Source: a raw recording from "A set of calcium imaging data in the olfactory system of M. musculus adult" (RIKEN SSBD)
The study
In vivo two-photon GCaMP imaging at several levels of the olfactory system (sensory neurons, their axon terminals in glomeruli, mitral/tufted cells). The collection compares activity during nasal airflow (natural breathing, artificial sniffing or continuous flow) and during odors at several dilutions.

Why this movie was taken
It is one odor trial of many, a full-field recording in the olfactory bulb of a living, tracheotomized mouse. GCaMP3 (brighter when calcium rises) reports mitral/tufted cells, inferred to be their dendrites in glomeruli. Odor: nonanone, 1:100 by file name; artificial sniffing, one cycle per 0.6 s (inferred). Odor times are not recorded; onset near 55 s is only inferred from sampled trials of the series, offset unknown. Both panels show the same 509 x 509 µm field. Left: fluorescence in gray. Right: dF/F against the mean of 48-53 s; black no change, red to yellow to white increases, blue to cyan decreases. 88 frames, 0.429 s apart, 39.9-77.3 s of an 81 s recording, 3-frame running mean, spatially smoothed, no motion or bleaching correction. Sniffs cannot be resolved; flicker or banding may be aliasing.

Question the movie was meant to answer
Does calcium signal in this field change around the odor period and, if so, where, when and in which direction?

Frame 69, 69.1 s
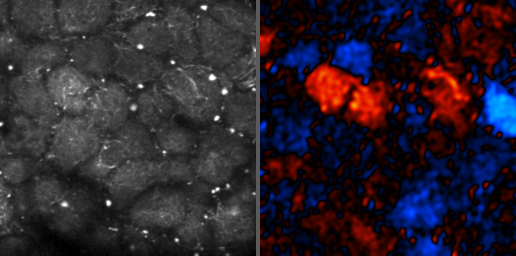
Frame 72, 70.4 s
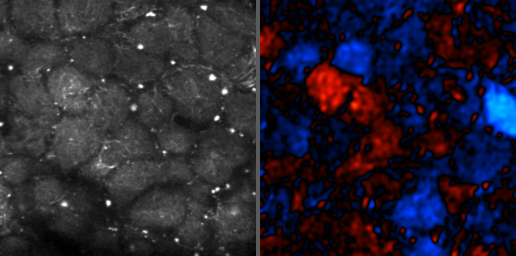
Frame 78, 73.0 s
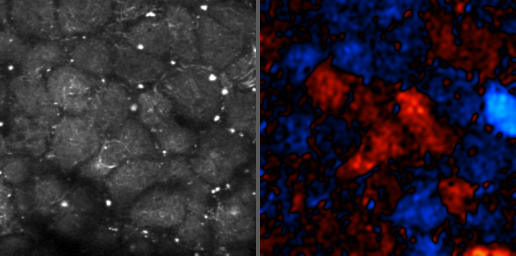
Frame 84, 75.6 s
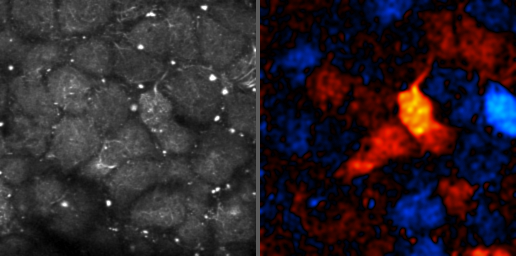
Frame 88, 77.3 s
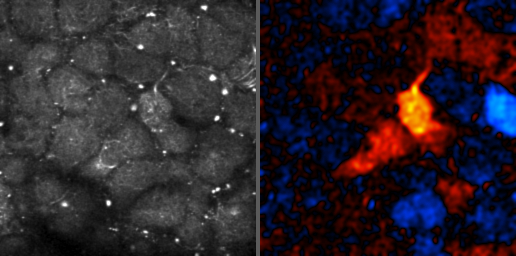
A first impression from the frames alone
A candidate OFF-only glomerulus: at or below reference during the odor, then sharply bounded excitation after the collapse. Seen: from about 56.7 to 68.3 s this territory sits at or slightly below reference, while the adjoining lower pair is among the strongest responders. A filled, sharp-edged rise appears at about 70.4 s, is clear by 71.7 s and lasts to 77.3 s. The notes mention only rises 'near the lower right' and do not treat this one as a separate response class. Inference: its mitral/tufted cells may be held down during the odor and released at offset (rebound or disinhibition). Unlike the smaller leader, it shows no ON response. Shifted bright spots lie close by, so movement of a border must be excluded.

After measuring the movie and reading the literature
A bulb patch that brightens after odor ends
In one mouse's olfactory bulb, a small patch changes little while its neighbours respond strongly to an odor, then dips briefly and brightens for at least several seconds after their response collapses, in all three trials examined.

What could not be tested comes first. There is no stimulus trace, blank trial, second odor, changed odor duration or image of the sensory axons. Locking to odor offset, and any mechanism, therefore remain inference.

What is seen is solid. During nonanone most of this field of mitral/tufted dendrites brightens. Wedged against a strongly responding pair of glomeruli is a dim territory about 62 µm across. While the pair sits at +110 to +170%, the patch stays within about 5% of reference for most of the odor. When the pair collapses at 67.9 s the patch dips to -12%, rises through +10% at 70.3 s and holds about +22% until the excerpt ends. The same dip and rise, in the same outline, occur in 3 of 3 trials, with lags of 2.40, 2.59 and 2.60 s.

A moving border cannot explain it: the tissue moves by about a pixel, and forced shifts change the patch by at most 1.1%. The late rise survives two other baselines in 3 of 3 trials and appears in the colour panel. Scatter cannot produce it, because the surroundings are then at or below baseline. Fine structure in the patch is largely preserved (r 0.94-0.96, against about 0.98 between pre-odor halves), so a large focus change is unlikely, though a small one is not excluded. The running mean and smoothing blur timing by about a frame but cannot make a rise lasting over 6 s; the excerpt does hide its end.

Several results narrow the reader's claim. The patch is not below reference during the odor. It drifts upward, reaching +11% in Nonanone_1, and in that trial the excess does not fade with distance from the bright neighbour. 'OFF-dominated' is safer than 'OFF-only'. The dip suggests suppression hidden under scattered light, but 1.5-5.9% of weak pixels elsewhere dip as far; only dip followed by a rise is unique to the patch. Ring subtraction gives values from slightly positive to nearly -50%, depending on trial and weight. 'Held down, then released' is thus plausible, not shown.

OFF responses in the bulb are known. The nearest paper I opened reports occasional OFF responses in single mitral cells and none among almost 1000 external tufted cell-odor pairs (PMC4219419). Juxtaglomerular OFF cells were shown to follow odor offset by varying its duration (PMC3578271). What is left as new is one whole territory behaving this way. The likely source paper and its Fig S4 could not be read, so this may already be plotted there.

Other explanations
1. Motion or border shift: under 3%. Forced shifts give 0.011 or less.
2. Focus change: under 5%. Fine structure within the patch correlates 0.94-0.96 between baseline and late, against 0.975-0.979 for two pre-odor halves. This is slightly lower, as a real intensity change or a small z-shift would make it, and bright-spot contrast in the field falls to a median 0.89-0.92. A small z-shift is therefore possible, but a field-wide shift does not predict a rise confined to this outline.
3. Scatter or out-of-plane light: under 5% for the rise; likely for part of the odor-period signal.
4. Delayed response timed from odor onset: about 10%. Half-off minus half-on is about 12 s in all three trials, so onset and offset cannot be separated.
5. Flow or pressure change, or residual odor at valve switching: about 15%. No blank; no comparable sustained response at odor onset.
6. Release from inhibition in the sensory axons: about 25%, not testable here.
7. Deeper neuropil or juxtaglomerular cells instead of one glomerulus: about 20%.

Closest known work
Nearest that I opened: PMC4219419 (passages read; Adam et al. 2014): mitral cells 'occasionally showed off-responses', citing Davison & Katz 2007 and Kato et al. 2012; none detected in almost 1000 external tufted cell-odor pairs. Same: OFF excitation in bulb output neurons. Different: single cells. Left as new: a whole, sharply outlined territory doing it in 3 of 3 trials.
PMC3578271 (passages read): OFF cells in the mouse glomerular layer, with varied odor duration showing offset locking, the test missing here. Different cell class and dye.
PMC8127944 (passages read): M/T glomeruli; counts 1 s after the plume because inhibition can induce rebound in tufted cells (citing Cavarretta 2018). Same idea; no OFF-only glomerulus in the passages read.
PMC8059884 (passages read): glutamate input with slow return after offset; no OFF-only class in the passages read.
PMC7335155 (passages read): inhibitory sensory-input responses in glomeruli; no rebound in the passages returned.
PMC5719977 (passages read): mitral cells with background odors; the passages returned contained no OFF response.
PMC11908152, PMC6367436 and PMC6597857 (keyword search only): no match for offset or rebound. PMC4633092 could not be opened.

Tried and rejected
Motion rejected as cause. Baseline noise and baseline choice rejected. Neighbour scatter rejected for the rise, not for the odor-period signal. Focus change tested with bright spots and local structure: unlikely, small shift not excluded. Ring subtraction rejected as proof of suppression (circular weight; sign depends on weight and trial). The dip alone rejected as distinctive. 'OFF-only' narrowed to 'OFF-dominated' because of odor-period signal up to +0.11. Rendering: 3-frame averaging (about 1.3 s) and spatial smoothing can blur the lag by about a frame and soften edges, but cannot create a rise lasting over 6 s in 3 of 3 trials; the excerpt ends at 77.3 s, so duration and recovery are unknown. The movie is a single plane as described, with no stated depth projection; light from other depths remains possible. Display gamma was inverted, but detector offset was not subtracted, so percentages in a dim patch are approximate. Checks failed or did nothing.

